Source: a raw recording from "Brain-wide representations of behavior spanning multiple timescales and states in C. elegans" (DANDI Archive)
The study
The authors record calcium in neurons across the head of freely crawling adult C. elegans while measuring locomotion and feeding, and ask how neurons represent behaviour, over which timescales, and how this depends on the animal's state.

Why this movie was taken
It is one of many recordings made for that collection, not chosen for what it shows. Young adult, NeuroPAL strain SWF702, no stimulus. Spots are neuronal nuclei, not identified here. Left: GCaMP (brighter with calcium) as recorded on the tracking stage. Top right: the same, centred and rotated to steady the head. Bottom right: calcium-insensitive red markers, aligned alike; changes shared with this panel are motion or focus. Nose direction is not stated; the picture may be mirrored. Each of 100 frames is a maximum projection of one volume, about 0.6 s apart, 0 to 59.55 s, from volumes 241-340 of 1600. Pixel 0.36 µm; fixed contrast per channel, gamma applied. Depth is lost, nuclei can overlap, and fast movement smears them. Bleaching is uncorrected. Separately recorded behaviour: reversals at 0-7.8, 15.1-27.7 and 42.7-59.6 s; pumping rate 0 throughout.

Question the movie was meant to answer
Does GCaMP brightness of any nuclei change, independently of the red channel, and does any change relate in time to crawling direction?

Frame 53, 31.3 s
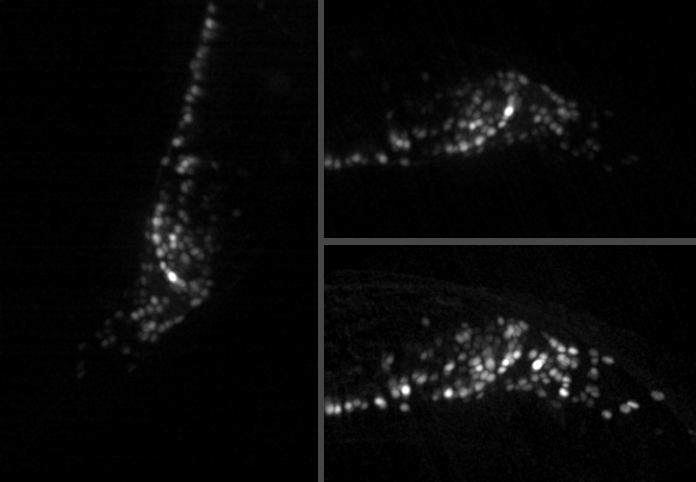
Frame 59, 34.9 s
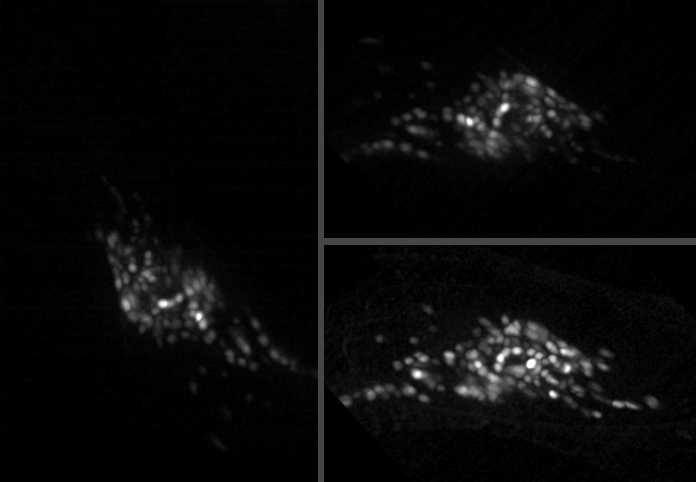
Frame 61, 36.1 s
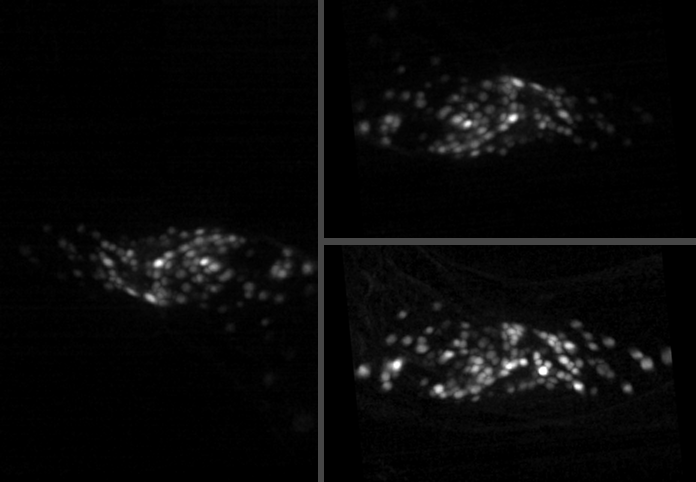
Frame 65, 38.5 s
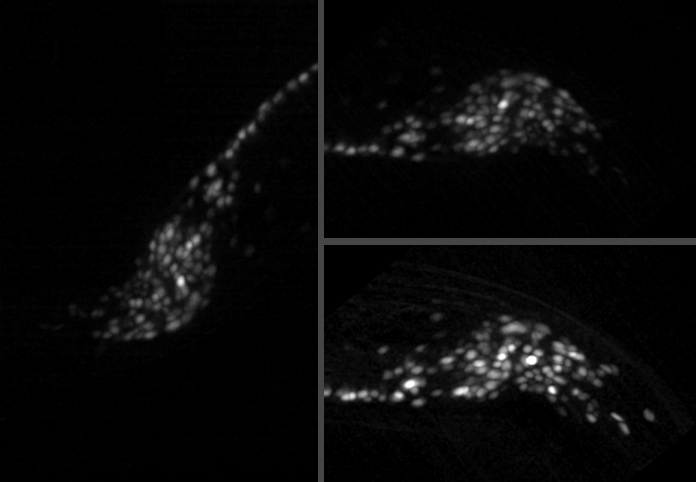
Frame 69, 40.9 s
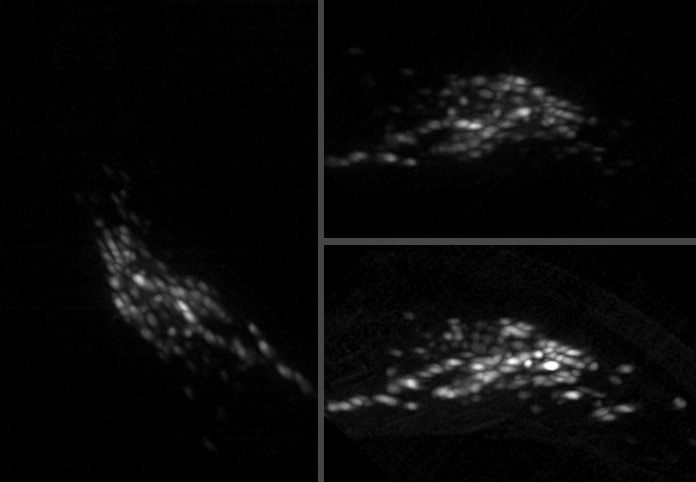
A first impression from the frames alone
Forward-favouring pair appears to combine crawling direction with ventral head bending. Frames: the pair brightens by 33.7-34.9 s in a ventral bend during forward crawling, drops about 30% by 38.5 s after the dorsal swing, and recovers by about 50% at 39.7-40.3 s with the next ventral bend. It fades from 43.3 s as reversal starts and stays dim in the deep ventral bend at 45.7 s. A red-poor nucleus in this place also rose in the first run's ventral loop. Inference: a bending signal gated by forward state. With two bend cycles it could also be a slow fluctuation.

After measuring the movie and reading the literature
Nucleus favours forward crawling; bend link unproven
In one crawling worm, a nerve-cell nucleus brightened late in each of two forward runs and faded around reversals, but its flicker in the one run that could be tested followed head bending no better than a slow random fluctuation might.

The tests that the bending claim needs come first. A velocity-by-curvature fit over the full recording, matched bends in both directions and the identity of the cells are all out of reach in a 100-volume excerpt. The one test that could be run went against certainty: fluctuations as slow as those of the main nucleus (P2) match curvature as well in 12% of simulations, and control traces correlate with curvature at 0.4-0.56 against 0.64 for P2.

The brightness changes themselves are seen. Of two red-poor nuclei beside a reversal-active red-rich one, P2 climbs from 517 to about 1150 between 30.1 and 34.3 s of forward crawling. It falls to 666 by 38.5 s, recovers to 997 at 40.3 s and drops to 490 by 45.1 s, after reversal begins at 42.7 s. The dip is already present in sharp frames. Only one of the two nuclei fades with the reversal at 43-45 s. After that P2 cannot be separated from its neighbour, so dimness in the deep bend at 45.7 s is not measurable.

Forward preference is reasonable for P2: its place brightened in 2 of 2 forward runs, late in the first, where the fall began before the reversal. P1 brightened in the second run only, and in the first its place read lower in forward crawling than in the following reversal. In 1 of 5 other movies a similarly placed nucleus is bright in 3 of 3 forward runs and rebuilds after 2 of 2 reversals, though its fall was measured only once and began just before the scored reversal. That it is the same cell is inferred.

The bend component remains untested rather than excluded. It rests on one dip and one recovery. In the first run the head was deeply ventral during slow forward crawling for 3-4 s before any rise was visible, though P2 was not separable then. The display also matters: depth projection and smoothing mix P2 with its neighbour, clipping flattens peaks, and a short excerpt makes a chance match with 1.5 bend cycles easy. Clipping in two other movies prevented a repeat test.

The nearest opened paper reports SMD neurons that follow head bends in forward but not reverse movement and SMB neurons that weaken in reversals (PMC11326294). The source paper was unreadable. Nothing new is established here; the sighting is of forward-favouring activity, with cause and identity unknown.

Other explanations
Forward-gated ventral-bend signal, as proposed (about 25%). For: the dip follows the dorsal swing and the recovery the next ventral bend at about 1.8 s; P2 falls in the ventral bend at 45 s in reversal. Against: about 1.5 bend cycles, p = 0.12, control traces correlate with curvature about as well, late rise in the first run, P1 follows loosely, no repeat.
Overlap in the depth projection, smear or clipping makes the dip (about 8%). For: P3 lies 5-10 px away, depth is lost, the movie is lightly smoothed, frames are smeared or clipped. Against: the dip is in sharp frames 62-64, P3 is nearly flat at the recovery (402 to 385), clipping can only shrink the dip.
Dependence on speed (about 7%, not tested; only 3-s means supplied). For: mean velocity is 0.09 mm/s at 30-33 s and 0.06 at 36-39 s. Against: differences are small, and in the first run the nucleus brightened while mean velocity went from 0.04 to 0.02 mm/s.

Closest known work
Nearest: PMC11326294 (passages read; Kramer 2024 preprint, later PMC13246447, not opened): SMD neurons oscillate with head bending in forward but not reverse movement; SMB oscillate and reduce activity in reversals; RIB, RID and AVB are listed as driving forward locomotion. Same: activity jointly dependent on direction and head bend. Differs: identified cells from 32 recorded animals, against 2 unidentified nuclei in 1 animal over 1.5 cycles. Left as new: nothing that these data establish.
PMC7014571 (passages read; Kaplan 2020): a slow forward/reverse cycle controls faster head oscillators; SMDV, RMEV and VB01 oscillate against SMDD and RMED. Same: slow state nesting bend-rate activity. Differs: identified cells, partly in immobilised animals.
PMC4854516 (passages read; Shen 2016): RME activity correlates with head bending. Differs: its reversal behaviour was not found in the passages read.
PMC6325537, PMC8439659: abstracts only.

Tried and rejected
Other movies: the 49361 disc trace is flat in forward runs because the nucleus clips (541-578 against a ceiling of 597.6). A ring that avoids most clipping gave r between -0.11 and 0.26 over lags; it includes neighbours, so it is weak and not a negative result. 49366: a forward-bright red-poor nucleus sits more dorsally and clips; automatic tracking jumped at frames 45-49, so its correlations are discarded, and it is not counted as a repeat. 49378 and 49380: no confident match by eye. 49363: only sampled frames viewed, not measured.
Normalising by the nuclei's own red was rejected because that red is largely neighbour light. In frames 21-22 the disc has red 399-491, so its green is P3 light and is not used. Curvature comes from nuclear positions, not body outline; the ventral side was inferred from the nerve-cord chain.
No tool call remained for a further test at revision; the counts above come from checks.

